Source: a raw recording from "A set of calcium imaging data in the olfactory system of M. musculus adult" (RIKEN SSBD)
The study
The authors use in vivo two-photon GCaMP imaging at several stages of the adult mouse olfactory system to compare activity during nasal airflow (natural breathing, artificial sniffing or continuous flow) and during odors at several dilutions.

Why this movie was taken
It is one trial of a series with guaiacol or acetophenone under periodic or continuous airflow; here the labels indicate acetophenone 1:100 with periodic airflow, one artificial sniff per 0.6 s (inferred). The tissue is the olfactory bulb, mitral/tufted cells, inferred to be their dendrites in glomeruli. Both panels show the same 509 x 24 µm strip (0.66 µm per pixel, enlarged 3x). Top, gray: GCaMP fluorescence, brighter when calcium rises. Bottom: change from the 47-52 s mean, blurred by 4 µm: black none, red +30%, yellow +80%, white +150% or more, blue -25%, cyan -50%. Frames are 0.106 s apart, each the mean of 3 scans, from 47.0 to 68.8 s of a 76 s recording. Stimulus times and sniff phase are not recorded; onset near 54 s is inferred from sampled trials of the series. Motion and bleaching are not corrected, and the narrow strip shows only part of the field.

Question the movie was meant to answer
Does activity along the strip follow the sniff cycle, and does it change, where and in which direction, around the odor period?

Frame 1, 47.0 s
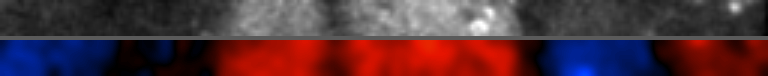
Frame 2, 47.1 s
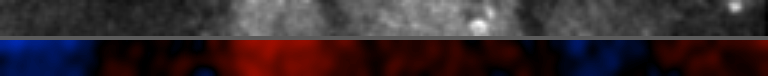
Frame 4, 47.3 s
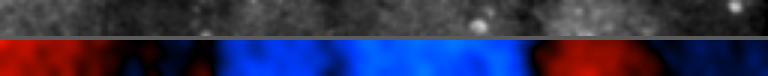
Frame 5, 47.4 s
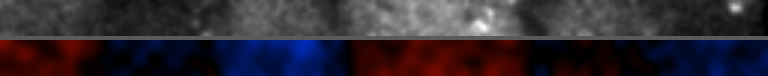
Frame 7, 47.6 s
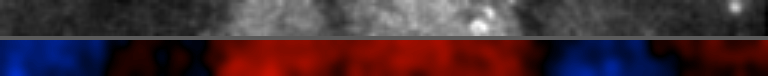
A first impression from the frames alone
An almost airflow-silent glomerulus acquires an airflow rhythm that outlasts the odor by eight seconds. Before about 54.4 s the kymograph shows only weak, irregular fluctuation. After the collapse near 60.5 s it shows regular pulses to the last frame, with no clear decay in the final seconds. Residual odor drawn in by each sniff should usually fade, so the sustained amplitude leaves room for lasting sensitization of sensory axons or tufts to airflow, or for loss of inhibition. Adsorbed acetophenone in the tubing or mucus remains the simplest explanation. The persistence is seen; the cause is inferred.

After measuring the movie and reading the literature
After odor, airflow rhythm returns half a sniff late
In both trials examined, a patch of mouse smell circuitry that barely reacted to clean air pulses followed every pulse for at least eight seconds after acetophenone ended, but about half a sniff out of step with its odor response and slowly fading.

Untested first: there is no sniff or odor trace, no blank trial and no guaiacol trial with pulsed air, so the cause stays open. All movies appear to be one field.

Each glomerulus gathers input from one type of smell receptor, and many also respond to moving air. The first reader reported that a glomerulus nearly silent to clean air acquires an airflow rhythm after acetophenone. That holds in 2 of 2 pulsed trials: amplitude 0.009 before odor, then 0.058 falling to 0.033 in movie 68 and 0.051 falling to 0.031 in movie 67. The claim of no decay is wrong; the rhythm fades with a time constant near 12 s.

Timing is the more informative feature. During odor this glomerulus peaks with a stable neighbor (lag 0.01-0.02 of a cycle). Within about one cycle of offset the lag becomes 0.56-0.57 and holds. A second glomerulus, strongly driven by clean air beforehand (0.08-0.11), is quenched during odor and returns at 0.57-0.58. That is 2 of 6 regions. The first has no reliable clean-air phase, so only the second shows a change in its clean-air response. The same fine structures seem to carry odor and post-odor activity (map r 0.64, 0.73).

Odor left in the tubing and drawn in by each sniff should peak near the original phase; a 0.33 s delay far exceeds published dilution delays. Simple sensitization does not predict that an already airflow-driven glomerulus changes phase.

I infer that after acetophenone air pulses suppress these two glomeruli and activity appears in the gaps (about 40%). Under continuous air the second falls nearly silent for seconds (0.24-0.26 to about 0.07). The main rival is odor in the mucus that each pulse washes away and that recovers between pulses (about 28%).

Against my reading: a neighbor's trace fits 90% of the target's post-odor signal, and the target's texture changes, which would suit spill or axial motion. But that neighbor's weight was near zero before odor, amplitude dips at the border and other textures stay stable. The neighbor is also raised after acetophenone in continuous air, so leftover drive is not special to the target. Averaging three scans and cropping to a strip could not shift only two regions, but the excerpt hides when the rhythm ends.

Persistent, inverted post-odor glomerular patterns are published for mitral/tufted dendrites, acetophenone included (PMC13066794). A half-sniff displacement within a glomerulus was not in the passages read. Iwata et al. 2017, the probable source, and the 'odor afterimage' paper were unreadable. Decisive tests: blank-valve trials, odor measured in the nose, a pause in airflow, and sensory-axon imaging.

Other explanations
1. Acetophenone held in mucus, washed by each pulse and re-accumulating between pulses. For: decay near 12 s, raised floor in T, raised a and T under continuous air. Against: does not alone explain c, unless acetophenone also inhibits c's sensory neurons. Probability 0.28.
2. Residual odor drawn in by each sniff (the reader's simplest account). For: slow decay. Against: needs a 0.33 s delay, whereas PMC4672005 quotes 50 ms per tenfold dilution in anesthetized animals and a few ms per threefold in awake mice; phase steps then holds while amplitude fades. Probability 0.10.
3. Sensitised airflow drive in T. For: T takes the phase of air-driven neighbor a. Against: decay; c, already airflow-driven, also changes phase. T itself has no reliable earlier airflow phase to compare. Probability 0.12.
4. Different dendrites active after odor (mitral versus tufted prefer different phases, PMC7378796). For: T's mean texture changed from pre-odor. Against: odor and post-odor amplitude maps agree. Probability 0.05.
5. Spill, axial motion or display artefact. For: a's trace fits T after odor. Against: a's weight was about zero before, border dip, stable neighbor textures, repeatable odor-like map. Averaging three scans per frame leaves 5.65 frames per cycle and acts on all regions alike, so it cannot create a shift in only T and c. Probability 0.05.

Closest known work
Nearest opened: PMC13066794 (passages read): mouse mitral/tufted glomerular GCaMP6f with 5 s odor pulses including acetophenone; post-odor patterns are anticorrelated with odor patterns and persist for seconds to a minute. Same: inverted, lasting after-activity. Differs: inversion is across glomeruli in response size. Left as new: a half-sniff displacement within 2 glomeruli of one field, in the passages read.
PMC6597857 (passages read): artificial inhalation; small transients just after odor are attributed to incomplete clearance; clean-air inhalation can suppress mitral/tufted cells. Differs: no persistent displaced rhythm in those passages.
PMC7378796 (passages read): mitral and tufted cells have different sniff phases in odor-free air. Differs: not post-odor.
PMC8059884 (passages read): some glutamate signals return slowly to baseline after odor. Differs: no phase inversion in those passages.
PMC4672005 (passages read): concentration latency shifts, far below 0.33 s.
PMC12506969 (passages read): airflow sensing, not post-odor phase.
Not readable: Patterson et al. 2013 'odor afterimage' (PMC3761593, refused), Matsumoto et al. 2009 persistent mitral discharge (cited), Iwata et al. 2017.

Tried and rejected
Rejected: sustained amplitude without decay; lateral spill from neighbor a (and weight near zero before odor); lateral drift; saturation and floor clipping; duplicate trials; T's pre-odor phase as a real baseline (map does not repeat); different fine structures during and after odor. A generic after-effect of strong activation is weakened, not excluded: guaiacol drives T harder (0.46-0.49 versus 0.29-0.35), yet T is back at baseline by 62.8-64.6 s, but dilution differs and air was continuous. Ten searches did not find sniff-phase inversion after odor.

